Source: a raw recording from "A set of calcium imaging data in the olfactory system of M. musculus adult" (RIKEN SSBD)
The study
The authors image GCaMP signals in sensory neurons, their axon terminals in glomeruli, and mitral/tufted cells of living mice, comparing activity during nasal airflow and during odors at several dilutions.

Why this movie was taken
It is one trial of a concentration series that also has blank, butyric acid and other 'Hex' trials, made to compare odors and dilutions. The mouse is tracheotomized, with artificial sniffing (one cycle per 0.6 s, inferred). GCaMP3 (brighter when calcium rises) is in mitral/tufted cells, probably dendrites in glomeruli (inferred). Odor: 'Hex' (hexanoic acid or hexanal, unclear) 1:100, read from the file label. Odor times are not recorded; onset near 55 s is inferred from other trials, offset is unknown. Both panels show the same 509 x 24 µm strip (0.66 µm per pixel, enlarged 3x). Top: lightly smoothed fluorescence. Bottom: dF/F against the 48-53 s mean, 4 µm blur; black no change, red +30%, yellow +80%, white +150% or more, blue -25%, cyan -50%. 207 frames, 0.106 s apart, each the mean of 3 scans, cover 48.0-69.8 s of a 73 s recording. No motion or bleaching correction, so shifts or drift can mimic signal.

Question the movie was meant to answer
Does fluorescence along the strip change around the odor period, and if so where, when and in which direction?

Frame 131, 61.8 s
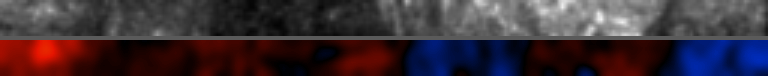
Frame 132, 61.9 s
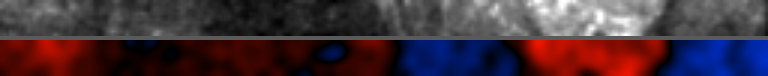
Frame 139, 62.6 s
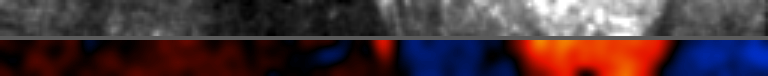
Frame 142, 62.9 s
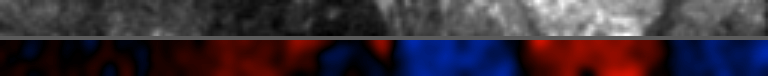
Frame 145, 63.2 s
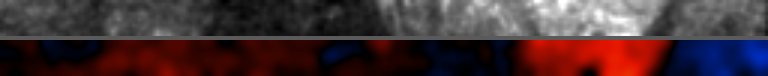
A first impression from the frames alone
One probable glomerulus is strongly excited only around or after the inferred odor end, in sniff-locked pulses. Seen: this patch shows no sustained excitation from 55 to 61 s. It then jumps from about 4% to 21% in one step at 61.9 s, reaches about 40% at 62.1 s and 37% at 62.6 s with incomplete troughs, then 24% at 63.2 s and near baseline by 64.1 s. Per the notes, the weaker 'Hex' trial shows it and the blank does not, and butyric acid excitation in the same strip collapses at 61.0-61.5 s. Established: odor-offset responses exist in mitral/tufted dendrites. Inference: odor removal releases inhibition, and each sniff then drives a disinhibited tuft. A concentration optimum crossed as residual odor washes out would also give a delayed, sniff-paced burst.

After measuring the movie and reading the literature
One smell-processing patch fires when the odor ends
In one living mouse, a probable glomerulus in the olfactory bulb stayed near baseline during most of an odor, then pulsed for about three artificial sniffs around the odor's inferred end, in 2 of 2 trials (one at each of two dilutions), although odor timing was not recorded.

The deciding tests cannot be run: odor duration was not varied, valve traces are missing, and each dilution was given once. What follows is one patch in one mouse.

A glomerulus usually reports an odor while it is present. One bright, sharply bounded patch, probably one glomerulus, does nearly the opposite for 'Hex'. At 1:100 it averages +1.5% from 55.5 to 61 s (baseline SD 6.5%), then pulses at about the sniff period: 24, 27, 60, 53 and 37%. Its 1.8-s mean reaches 37%, against a maximum of 10.9% in about 32 non-odor windows. The 1:8100 trial reaches 29.7%, so 2 of 2 Hex trials exceed the null. Image shift is at most 0.2 px; fine contrast falls 14% in the patch but not in the near half, so neither movement nor a general focus change is likely.

Several measurements narrow this. The rise builds over two sniffs rather than in one step. The blank has a weak rise at the same time. At 1:8100 most of the strip also rises, by 14-23%, so the response is clearly confined to the patch in only 1 of 2 trials. Butyric acid excites the patch at onset in 2 of 2 trials and gives a clear offset burst in 0 of 2.

Is it caused by odor end? In the 1:100 trial a neighbor responding throughout the odor falls from a 90% pulse at 61.55 s to 16% one sniff later, as the main burst starts; butyric acid responses halve at 61.1-61.65 s. An odor-end response is best supported, about 65%, but a fixed delay from onset is not excluded. An airflow or valve transient probably contributes, since the far-left patch bursts after 4 of 4 odor trials. Washout through an optimal concentration is less likely: there is no onset transient, and the first raised sniff is about the same despite an 81-fold difference.

The inhibitory-release mechanism is untested. The patch dips briefly at odor onset in 2 of 2 Hex trials (-8.1%, marginal, and -15.7%, against a null minimum of -6.6%), but suppression does not last, and neighbors behave inconsistently between trials.

OFF responses are known. The nearest paper I opened reports OFF juxtaglomerular cells that track odor duration, and OFF signals in 2% of 91 responding glomerular regions (PMC3578271); mitral cells occasionally show them (PMC4219419). What may be left is sniff-resolved offset pulses in one mitral/tufted patch at two very different dilutions. The source paper could not be read and may plot this trace. I score it as a new case of a known kind.

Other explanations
1. Valve or airflow transient acting on flow-sensitive neurons: about 20% as main cause, likely a contributor. For: the blank's weak rise at the same time; the left patch x 5-90 bursts in 4 of 4 odor trials (57-70%); 12 of 14 segments rise at 1:8100. Against: weak blank, no clear burst of this patch in 2 of 2 butyric acid trials. Whether the valve switched in the blank is unknown.
2. Washout through a concentration optimum: about 15%. For: the largest pulse comes earlier in the burst at 1:100, and butyric acid shows the patch can be excited. Against: no onset transient (max 12% and 0%); no sustained excitation at 1:8100; the first raised sniff is about the same in both (27% at 61.45 s, 36% at 61.24 s) despite an 81-fold difference. Slow desorption or two-component clearance would weaken this argument.
3. Long-latency onset response: about 10%. Needs varied durations; not excluded. Onset markers differ by trial and are too imprecise to decide.
4. Spontaneous event: about 3%. 5. Residual butyric acid: about 3%; it drives the near half more (about 200%), which is below baseline in the burst.
6. Motion, focus, bleaching, saturation: about 2%. The patch's 14% contrast drop is the one measurement in favor; diffuse brightening predicts it as well.

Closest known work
Nearest: PMC3578271 (opened, passages): mouse bulb two-photon imaging of juxtaglomerular neurons; OFF cells whose latency follows odor duration, 3% of 1073 responding cells and 2% of 91 responding glomerular regions. Same: calcium rise at offset, including glomerular regions. Differs: other cell types, and duration was varied there but not here. Left as possibly new: one mitral/tufted patch with sniff-resolved offset pulses at two dilutions 81-fold apart, excited at onset by butyric acid.
- PMC4219419 (opened, passages): mitral cells occasionally show OFF responses (citing Davison and Katz 2007, Kato 2012), none in almost 1000 external tufted cell-odor pairs. Differs: single cells.
- PMC6397952 (opened, passages): mitral/tufted cells sensitive to sniff-to-sniff concentration change; 46 of 49 rise with increments and fall with decrements. Differs: two-fold steps, spikes.
- PMC11908152 (opened, passages): non-monotonic concentration responses in mitral/tufted glomeruli, basis for the washout rival; 'offset' and 'removal' gave no match.
- PMC8059884 (opened, passages): suppressed calcium nearly always accompanies suppressed glutamate input, a caution against a purely postsynaptic account.
Abstracts only: PMC5719977, PMC6597857, PMC3610170.

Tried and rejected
Image shift, duplicate frames, saturation, patch non-uniformity and color-scale errors do not explain the burst. Focus test run in a check: contrast falls in the patch only. Reduced resting sniff modulation during odor, as a sign of inhibition: not clearly found. A one-sniff later start at 1:100, which I first read as a latency shift: sniff alignment shows the first raised sniff is about the same, only the growth differs. My first statement that neighbors always fall in the burst: wrong at 1:8100, withdrawn. Ten literature searches found no report of this exact combination; that is weak evidence of absence.
Processing: the movie averages 3 scans per 0.106-s frame, blurs by 4 um in the dF/F panel and excerpts 48.0-69.8 s. Blur cannot create a multi-sniff burst across a patch this wide, and the gray panel shows it independently of the dF/F baseline. But the excerpt omits the first 48 s, so slower drift or earlier similar bursts were not checked; clipping may reduce peaks; unsubtracted offset affects percentages.

